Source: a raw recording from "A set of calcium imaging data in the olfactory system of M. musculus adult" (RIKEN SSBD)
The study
A collection of in vivo two-photon GCaMP recordings from sensory neuron cell bodies, their axon terminals in olfactory bulb glomeruli, and mitral/tufted cells, comparing activity during nasal airflow and during odors at several dilutions.

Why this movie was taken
It is one trial of many, not chosen for its content. A living, tracheotomized mouse receives artificial sniffing (one cycle per 0.6 s, inferred) and ethyl hexanoate 1:100 (inferred from the label) for 12 s. Onset at about 55 s is inferred, not recorded, so the odor would end near 67 s. GCaMP3 reports calcium in mitral/tufted cells, probably dendrites in glomeruli (inferred). Both panels show the same 322 x 24 µm strip, 0.66 µm per pixel. Top: gray fluorescence, fixed contrast. Bottom: dF/F against 48-53 s; black no change, red to yellow to white increase, blue to cyan decrease. There are 285 frames, 0.098 s apart, each the mean of 3 scans, covering 48.0-75.9 s of an 81 s recording. Blurring and the narrow strip limit detail; motion and bleaching are uncorrected, and detector offset is not subtracted.

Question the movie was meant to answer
Does mitral/tufted cell calcium change around the odor period or with the sniff cycle, and if so where, when and in which direction?

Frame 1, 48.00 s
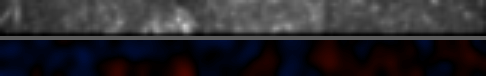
Mitral and tufted cells, the output neurons of the olfactory bulb, probably fill this strip with their apical dendritic tufts. In the mouse generally, each tuft enters one glomerulus, where axons of sensory neurons sharing one odorant receptor release glutamate onto it. Local periglomerular and short-axon cells inhibit both sides of that synapse, so an odor can raise output-cell calcium in some glomeruli and lower it in others. Sensory neurons can also respond to airflow pressure itself, so each artificial sniff, drawn here about every 0.6 s, may drive the circuit without odor. The trial asks what ethyl hexanoate adds to, or takes from, that rhythm.

At 48 s, about 7 s before the inferred odor onset, the cells are in their airflow-only state. GCaMP3 fluorescence is uneven, with a bright cluster left of centre and a broad, moderately bright neuropil patch beside it, possibly parts of different glomeruli; resting brightness mixes indicator expression, dendrite density and calcium, so it does not rank activity. Weak rises and falls lie side by side without filling any one patch. Because this moment belongs to the reference period, they could be sniff-linked or spontaneous calcium fluctuations, noise or slight brain motion, and one frame cannot separate these.

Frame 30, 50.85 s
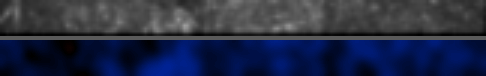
Still in airflow alone, the mitral and tufted cell dendrites rise and fall about once per inferred sniff, without a sustained change in calcium. In the bright cluster, GCaMP3 reaches lows near 48.4, 49.1, 49.7, 50.3 and 50.85 s, about 0.6 s apart and 8-11% below reference, and recovers to slightly above it between them. The neuropil patch and the dim dendrites beyond it swing nearly in step. The dendrites on the cluster's other side follow weakly and less regularly; at 48.5 s they are raised while the cluster and patch dip. Five evenly spaced cycles argue against noise or random spontaneous firing. They fit nasal airflow driving sensory axons, which then excite tufts to different degrees in neighbouring glomeruli; sensory neurons are known to follow airflow partly by mechanosensation [PMC7378796].

Because so much of the strip swings together, a focus shift at the sniff rhythm could still add to it, but sideways tissue movement does not follow this period. The strip-wide dip at 50.85 s is one more low of the same cycle. It cannot be odor inhibition, because the inferred onset is still 4 s away.

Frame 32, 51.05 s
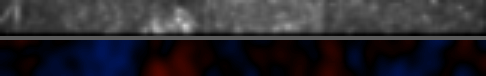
Calcium in the dendrites of the bright cluster rebounds here, still in airflow alone, as it has after each earlier low. GCaMP3 in the cluster climbs in two similar steps from about 10% below its reference to slightly above it within 0.2 s, and the cluster keeps its position and outline as it brightens. The recovery is uneven: the neuropil patch on one side returns to mixed values near reference, while the dimmer dendrites on the other side stay low.

This difference makes a uniform drop in brightness a poor explanation for the whole swing, although a small focus shift could still affect neighbouring structures unequally. A new burst of sensory glutamate reaching the cluster's tufts could produce such a rise, and its speed is plausible for GCaMP3. The low arrived about 0.6 s after the one before it, and this is the fifth such rebound since 48 s, so airflow locking now rests on repeated cycles rather than on one weak swing.

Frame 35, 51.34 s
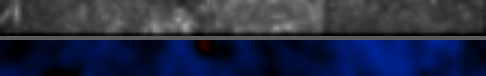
The dendrites lose the cluster's brief calcium rise and head into the next low of the airflow rhythm. GCaMP3 in the bright cluster stays slightly above reference until 51.24 s, then drops below it by 51.34 s along with nearly the whole strip. The dim dendrites beyond the neuropil patch begin falling earlier, over about 0.3 s, and end lowest, about 10% below reference.

That slower decline could be calcium clearing after a sniff-driven rise. The cluster's quicker step, about 7% within 0.1 s, does not demand motion either, since a half-time near 0.13 s is implied for GCaMP3 at body temperature in vitro [PMC4630588]. A small spot beside the cluster brightens as its neighbours dim, so a slight focus shift may still contribute locally.

The cluster crosses below reference about 0.6 s after its previous crossing near 50.65 s. The fall therefore arrives on schedule, which supports airflow locking.

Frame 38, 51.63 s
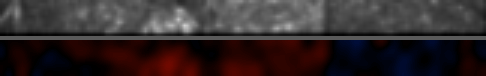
The mitral and tufted cell dendrites complete another dip and rebound in airflow alone. GCaMP3 falls a little further in the bright cluster until 51.44 s and partly recovers by 51.54 s. By 51.63 s it is above reference across the cluster and much of the neuropil patch. The dim dendrites beyond the patch also recover, but only to near or slightly below reference. The rise stops near the patch's border, as expected if glomeruli differ in airflow-driven sensory input.

The low at 51.44 s falls about 0.6 s after the one at 50.85 s and is the sixth in an even series, so the rhythm is steady at the inferred sniff period. The tracheotomized animal breathes on its own clock, and the slight sideways movement of the tissue does not share this period, which makes breathing a weaker explanation. A focus shift remains possible: the cluster looks softer at the low and crisper at the rise, although falling calcium would also lower its contrast.

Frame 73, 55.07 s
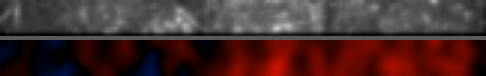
Calcium rises in the mitral and tufted dendrites of the neuropil patch and the dimmer region beyond it, just as odor is inferred to begin. Until then the airflow rhythm continues. The bright cluster peaks six times between 51.73 and 54.78 s, about every 0.6 s and 10-17% above reference, and falls to or below reference between peaks. The patch and the dimmer region pulse at nearly the same times, by up to about 10%. Such regularity favors sniff-driven input over random bursts.

At 55.07 s GCaMP3 reaches 12-14% in the patch and the region beyond. This barely exceeds their earlier peaks, but it comes at a phase when they had been near or below reference, so the rhythm alone does not predict it. The rise crosses the patch border that confined the 51.63 s rebound, whereas the bright cluster stays near reference. Such selectivity argues against a uniform brightness change, though not against an uneven focus shift. Ethyl hexanoate may be starting to drive receptor inputs to these glomeruli. With onset timing uncertain and only one elevated moment, a spontaneous burst remains possible; persistence over further sniffs would favor odor.

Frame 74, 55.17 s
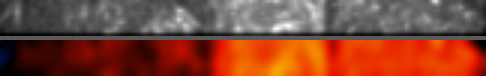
Mitral and tufted dendrites in the neuropil patch now respond strongly, most likely to ethyl hexanoate reaching the nose. Within 0.1 s, their GCaMP3 signal climbs far beyond any airflow-only swing described so far, and the fluorescence itself brightens across the patch. The rise stops abruptly at both edges of the patch, which is about 75 µm wide, a typical size for a mouse glomerulus. The dimmer region beyond rises less but almost evenly, with a weaker seam between the two. The 55.07 s rise that seemed to cross one border therefore probably began in two adjacent responsive glomeruli.

Sensory axons probably release a synchronized burst of glutamate here; depolarization and spikes would then open calcium channels throughout the tufts, with external tufted cells possibly amplifying the drive. The bright cluster rises only weakly, within its earlier range, so its receptor may be poorly activated. These sharp borders make a focus shift an unlikely main cause. Persistence must still separate odor from one exceptional burst.

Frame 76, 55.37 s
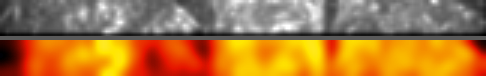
Ethyl hexanoate probably recruits a third glomerulus here, later than the first two. The mitral and tufted dendrites beyond the bright cluster, only about 10% above reference at 55.17 s, show a clear GCaMP3 rise by 55.27 s and by 55.37 s nearly match the neuropil patch. The responding area is about 70 µm wide, and its strongest signal follows a curved band of dendrites that also brightens in the raw fluorescence. The patch meanwhile climbs until 55.27 s and then levels off, while the region on its far side keeps rising.

A lag of roughly 0.1-0.2 s fits receptors of differing sensitivity crossing threshold as odor builds up within one sniff, though local inhibition could also delay output cells. The strip's outermost edge beside the late responder and the seam next to the bright cluster change much less, against a global brightness artifact; the narrow seam between the patch and its far neighbour is only moderately dimmer than either.

The bright cluster rises to about 30%, then stalls, beyond its airflow-only range; scattered light from its active neighbours may contribute.

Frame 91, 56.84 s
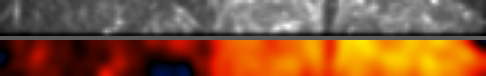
The odor response becomes a train of sniff-timed bursts and splits by glomerulus. In the mitral and tufted dendrites of the patch, GCaMP3 falls by about a third after the first burst, then surges to its highest level near 55.86 s, about 108% above reference, and surges again near 56.45 s. The region beyond follows, reaching about 90% both times. Bursts about 0.6 s apart keep the phase of the airflow-only rhythm, so odor seems to enlarge the drive of each sniff. They also supply the persistence that favors odor over one exceptional burst. Signal stays well above reference between bursts, probably because calcium does not clear within one sniff.

The late responder instead peaks near 55.47 s and decays straight through the second sniff to about 13% by 56.35 s, with only a small pulse near 56.55 s. Periglomerular or short-axon inhibition recruited by the first sniff, or sensory adaptation, could limit its re-excitation. The patch falls further between bursts than its far neighbour, leaving that neighbour stronger at 56.84 s.

The bright cluster also pulses with each sniff, by 27-30%, while its lower part sinks to or slightly below reference between pulses. This fits weak drive more than inhibition.

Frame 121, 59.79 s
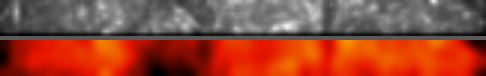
The three odor-driven glomeruli now burst once per sniff, and their balance shifts from one burst to the next. Five calcium peaks follow between 57.1 and 59.5 s, about 0.6 s apart, and the 59.79 s moment lies in the trough after the fifth. Mitral and tufted dendrites in the far glomerulus weaken steadily, from 86% above reference at the first of these peaks to 63% at the last. The patch holds at 72-77% and falls by roughly half between peaks, so its output is more sharply divided by sniff. The late responder recovers, from 29% to about 42%, so whatever limited it after the first sniff was temporary.

Opposite trends in neighbouring glomeruli argue against bleaching or a general loss of brightness. Sensory adaptation or growing inhibition could weaken the far glomerulus, while slower odor build-up or release from inhibition could favor the late responder.

The bright cluster keeps a weak response, rising 27-31% with each burst and returning to 5-10% between them. Because its pulses keep the timing of its airflow-only swings, odor may add a modest drive to existing sniff input, with some light scattered from its neighbours.

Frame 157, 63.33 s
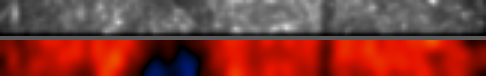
The mitral and tufted dendrites settle into smaller but regular sniff-timed bursts during the inferred odor. Six follow between 60.1 and 63.1 s, about 0.6 s apart. GCaMP3 peaks in the patch shrink from 65-68% above reference to 54%, and its lows between sniffs sink from about 35% to 23%. The far glomerulus holds its peaks longer, at 58-66% until 62.5 s, then reaches only 48% near 63.1 s. Sensory adaptation or feedback inhibition could lower the drive of each sniff, while slow bleaching could add to the decline. At 63.33 s all regions are near a trough, so the weak signal there is mostly the sniff cycle.

The late responder follows the sniffs less faithfully. It varies between 20 and 37% until 62.2 s, then reaches about 51% near 62.5 s. Variable sensory release or local inhibition could set this slower course.

The bright cluster also pulses with every sniff, by 18-25%, and falls to between -3 and 10% in the troughs, where its lower part can dip below reference. A dip confined to troughs is better explained by its existing sniff rhythm than by sustained lateral inhibition.

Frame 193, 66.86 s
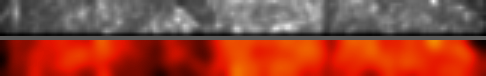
The mitral and tufted cells keep bursting with every sniff late in the inferred odor period, and the patch regains strength. Six bursts follow between 63.7 and 66.7 s. GCaMP3 peaks in the patch return to 55-65% above reference, from 54% before, so its earlier decline was not one-way adaptation or bleaching. The far glomerulus stays near 50%. Both fall to 25-31% between sniffs, and at 66.86 s both are on the way down from the sixth burst. Repeated sensory glutamate release probably sustains them, with inhibition adjusting the size of each burst.

The late responder swings more slowly and independently. It sinks to about 17% at 64.60 s, climbs to 45% by 65.6-66.1 s, then weakens. Slow changes in its receptor input or local inhibition could cause this. A thin process at the strip's outer edge, almost unresponsive in the first odor sniffs, now pulses to about 30%, which suggests slow recruitment, although a focus change may contribute.

The bright cluster continues its small pulses, 23-28% at each peak and 2-8% between, so it is weakly driven rather than inhibited. The falling signal at 66.86 s does not yet establish odor offset.

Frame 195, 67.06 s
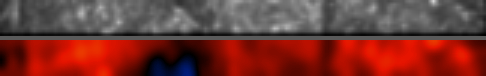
The mitral and tufted dendrites lose calcium together as a between-sniff trough falls due, but the patch drops further than it did between earlier odor sniffs. GCaMP3 in the patch falls in two steps over 0.2 s, from about 39% to 18% above reference; its previous lows since odor began stayed at 23% or more. Its far neighbour drops mainly by 66.96 s and then largely holds near its usual between-sniff level, while the late responder dips and partly recovers by 67.06 s. That split means uniform dimming cannot explain the whole change, and suggests each glomerulus keeps its own timing of input or inhibition.

The patch's fall is no faster than its decline after each earlier burst, so ordinary calcium clearance can account for it without a focus shift. The bright cluster's lower part sinks below reference, as in earlier troughs, favoring its recurrent rhythm over new odor-driven inhibition. Odor is inferred to end about now; failure of the next sniff to re-excite the patch would support offset.

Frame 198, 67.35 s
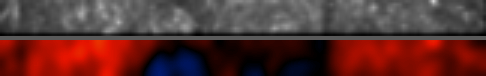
The mitral and tufted dendrites of the patch lose nearly all their odor response, while the glomeruli on either side remain active. GCaMP3 in the patch keeps falling, steeply until 67.16 s and then more slowly, to near reference and slightly below it in places by 67.35 s. This smooth tail looks like calcium clearance after input stops. The late responder and the far glomerulus instead rise together at 67.16 s, about when the next sniff is due, then weaken but stay clearly elevated. If a new sniff drove that rise, the patch failed to follow it.

Odor withdrawal could explain this, but the patch was the first to respond strongly, so high sensitivity alone would not predict it quitting first. Sensory adaptation or inhibition from the active neighbours could silence it early. The bright cluster also lacks its usual pulse, and its decrease widens by 67.35 s, as expected if its weak odor drive has gone; shared inhibition or motion is still possible. Offset remains unproven until the neighbours also decay.

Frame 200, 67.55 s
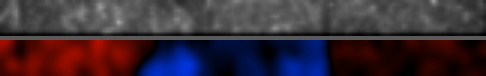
Odor drive is probably ending, as the glomeruli still active beside the patch now lose calcium too. GCaMP3 in the far glomerulus falls steadily from clearly elevated to barely above reference within 0.2 s. The late responder weakens more slowly and stays elevated, perhaps because its sensory input lasts longer or its receptor stays sensitive to the remaining odor.

The patch passes the test set at 67.06 s: it was strong at 65.68, 66.27 and 66.86 s, but one sniff later, at 67.45 s, it is around or below reference. This supports offset near the inferred 67 s, though one missed cycle is thin evidence.

By 67.55 s the patch's dendrites lie mostly below reference, ending sharply at the far glomerulus's border, and the bright cluster sinks further. Calcium clearance alone should stop near baseline, so post-odor inhibition by periglomerular or granule cells is possible. Accumulated bleaching or the recurring sniff-phase dip could also lower both; recovery over later sniffs would help separate these.

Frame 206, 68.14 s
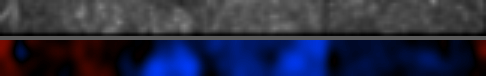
The glomeruli that outlasted the patch now lose their odor response too, so ethyl hexanoate drive has probably ended. In the late responder, GCaMP3 falls most by 67.84 s, then drifts close to reference by 68.14 s, as expected when calcium clears after sensory glutamate release wanes. The far glomerulus manages only a small rise at 67.84-67.94 s, then falls slightly below reference. The patch stays below reference throughout and misses a second cycle at 68.04 s, strengthening the case for offset.

The bright cluster's decrease eases as the far glomerulus rises, then deepens again. This shared swing could be residual airflow drive or motion. A sniff trough alone cannot explain the patch's low signal, which now lasts a full inferred cycle. Post-odor inhibition remains plausible, but bleaching could contribute; the elevated outer edges argue only against uniform bleaching or dimming.

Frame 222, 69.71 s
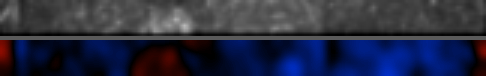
The olfactory bulb returns to airflow-only activity, and a small sniff rhythm resumes across the bright cluster, the patch and the far glomerulus. GCaMP3 in the cluster peaks near 68.53, 69.12 and 69.71 s, 0.6 s apart, with lows between, and by the last peak exceeds reference across most of the cluster. The mitral and tufted dendrites of the patch and the far glomerulus rise at nearly the same times, but only by a few percent and from a level below reference. This fits sniff-driven input, though a focus shift could still contribute.

The cluster's recovery means bleaching alone cannot explain its earlier drop. The patch stays about 7-13% below reference for more than two further sniffs, the far glomerulus sinks to a similar level, and the late responder drifts only slightly below. With no renewed odor burst, offset is now well supported. Such a glomerulus-specific loss argues against even bleaching, which would also lower the late responder, and against the baseline seen before odor, which did not drift down. Lasting inhibition or reduced sensory release after odor could hold these tufts low and shrink their airflow pulses; slow focus drift remains possible.

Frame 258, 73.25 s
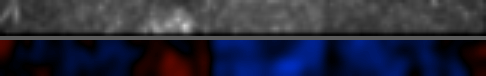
The odor-driven glomeruli settle differently after odor while the small sniff rhythm continues. In the bright cluster's mitral and tufted dendrites, GCaMP3 peaks about every 0.6 s at 3-6% above reference and falls to 5-8% below it between peaks. The patch and far glomerulus pulse in step, but their swings are about half as large as in the airflow before odor. Weaker sensory release, or inhibition that outlasts the odor, could reduce the response to each sniff; a modest loss of indicator brightness would not halve it.

The late responder follows a slower course, weakly above reference at 70.30-70.89 s and again near 72.1-72.7 s, then slightly below by 73.25 s. Spontaneous or airflow-driven input could fluctuate there, although small structures sharpen during some rises, so a focus shift may contribute.

The patch stays below reference, while the far glomerulus climbs nearly to reference by 72.66 s and falls again by 73.25 s. That reversal means irreversible bleaching cannot be the whole explanation; lingering inhibition that varies between sniffs, or motion, could add to it. The patch's lowest spot barely moves, which could equally reflect a slightly displaced dendrite. No burst of odor-response size returns.

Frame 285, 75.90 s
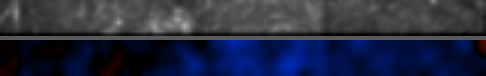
The olfactory bulb ends the recording in airflow-only activity, with a weak, steady rhythm and no new odor response. In the bright cluster's mitral and tufted dendrites, GCaMP3 peaks near 73.35, 73.94, 74.52, 75.11 and 75.70 s, about 0.6 s apart, with lows midway between. These peaks keep the same phase as those before odor, as expected if an uninterrupted artificial sniff drives them. The lows concentrate along one edge of the cluster, so a focus shift at the sniff rhythm could still contribute, but sideways tissue movement does not follow this period.

The patch and far glomerulus pulse weakly in step. At 74.52 s the patch rises toward reference and the far glomerulus slightly above it, before both sink again. Bleaching alone therefore cannot explain their low signal; residual inhibition, reduced sensory release or focus drift could. The late responder fluctuates weakly near reference. Across the trial, odor strongly and reversibly raised calcium in three glomeruli and enlarged the bursts that each sniff evoked there, but proof of inhibition is lacking.

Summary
Mitral and tufted cells collect sensory glutamate within glomeruli, where local interneurons also inhibit them, so each glomerulus can respond differently to one odor. Their dendrites probably fill this strip. During airflow alone (48-55 s), GCaMP3 rises and falls every 0.60 s, by about 7-8% around its mean in the bright cluster, 4-5% in the patch and far glomerulus, and least in the late responder. Calcium rises at 55.07 s in the patch and far glomerulus, surges at 55.17 s, and reaches the late responder by 55.27-55.37 s. The next burst, at 55.86-55.96 s, is the largest (patch about 108%, far glomerulus 89%). For about 12 s the patch and far glomerulus then burst once per sniff in the phase of the earlier rhythm, shrinking and partly recovering. The late responder follows a slower, less regular course, and the bright cluster pulses weakly but with every sniff. From 66.96 s the patch loses its response first, reaching reference by about 67.4 s. The far glomerulus and late responder follow by about 68.1 s. Afterwards the small rhythm resumes at the same phase; the patch and far glomerulus remain below reference on average, with smaller pulses, while the late responder fluctuates near it.

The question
The movie answers most of it. Around the inferred odor period, calcium clearly rises in three probable glomeruli (55.17-55.37 s) and falls back near the inferred offset (66.96-68.14 s). Sharp borders and different time courses argue against global brightness change. Onset was inferred, and no blank trial was examined, so timing supports an odor cause without proving it. Calcium also follows a 0.60 s cycle, the inferred sniff period, before, during and after odor at one phase. Three other trials of this field show the same period; where their rhythm runs later on the clock, the first odor burst comes later too, by 0.2-0.3 s, as sniff gating predicts. Odor enlarges the cycle nearly fourfold in the patch, more than its mean brightness grows. The smaller airflow-only rhythm probably reports mechanical drive of sensory neurons, but a focus shift locked to the sniff cannot be excluded without an airflow trace and a reference dye; sideways movement does not share the period. Decreases during odor in the bright cluster are only sniff troughs (63.33 s). After odor the patch and far glomerulus fall below reference, which inhibition could explain but does not prove.

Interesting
1. Onset and offset order do not mirror each other. The patch responds strongly early (55.17 s) yet quits first, while the far glomerulus lasts about 0.3 s longer and the late responder is still elevated at 67.55 s. The patch also stops before the far glomerulus in all three other trials, and before the late responder in two of them. Receptor affinity, adaptation or inhibition could differ. Confidence in the order is high for patch against far glomerulus; its cause is unknown. Test it with several dilutions, a measured odor trace and imaging of sensory axon terminals.

2. After odor, the patch and far glomerulus sit about 7-11% below reference and their airflow pulses fall to roughly half, while the late responder stays near baseline. The other trials repeat this (6-21% below). Lasting inhibition or reduced sensory release fits better than even bleaching. Confidence is high in the decrease and moderate in the reason. Test it with a calcium-insensitive reference dye, blank trials and local GABA receptor block.

3. The late responder is loosely tied to the sniff: it sinks to about 17% at 64.60 s and climbs to 45% by 65.59 s while its neighbours burst regularly, and its time course differs from trial to trial. Local inhibition or variable sensory release could gate it. Confidence is moderate, because focus may contribute. Test it by imaging glutamate and output-cell calcium together, with airflow recorded.

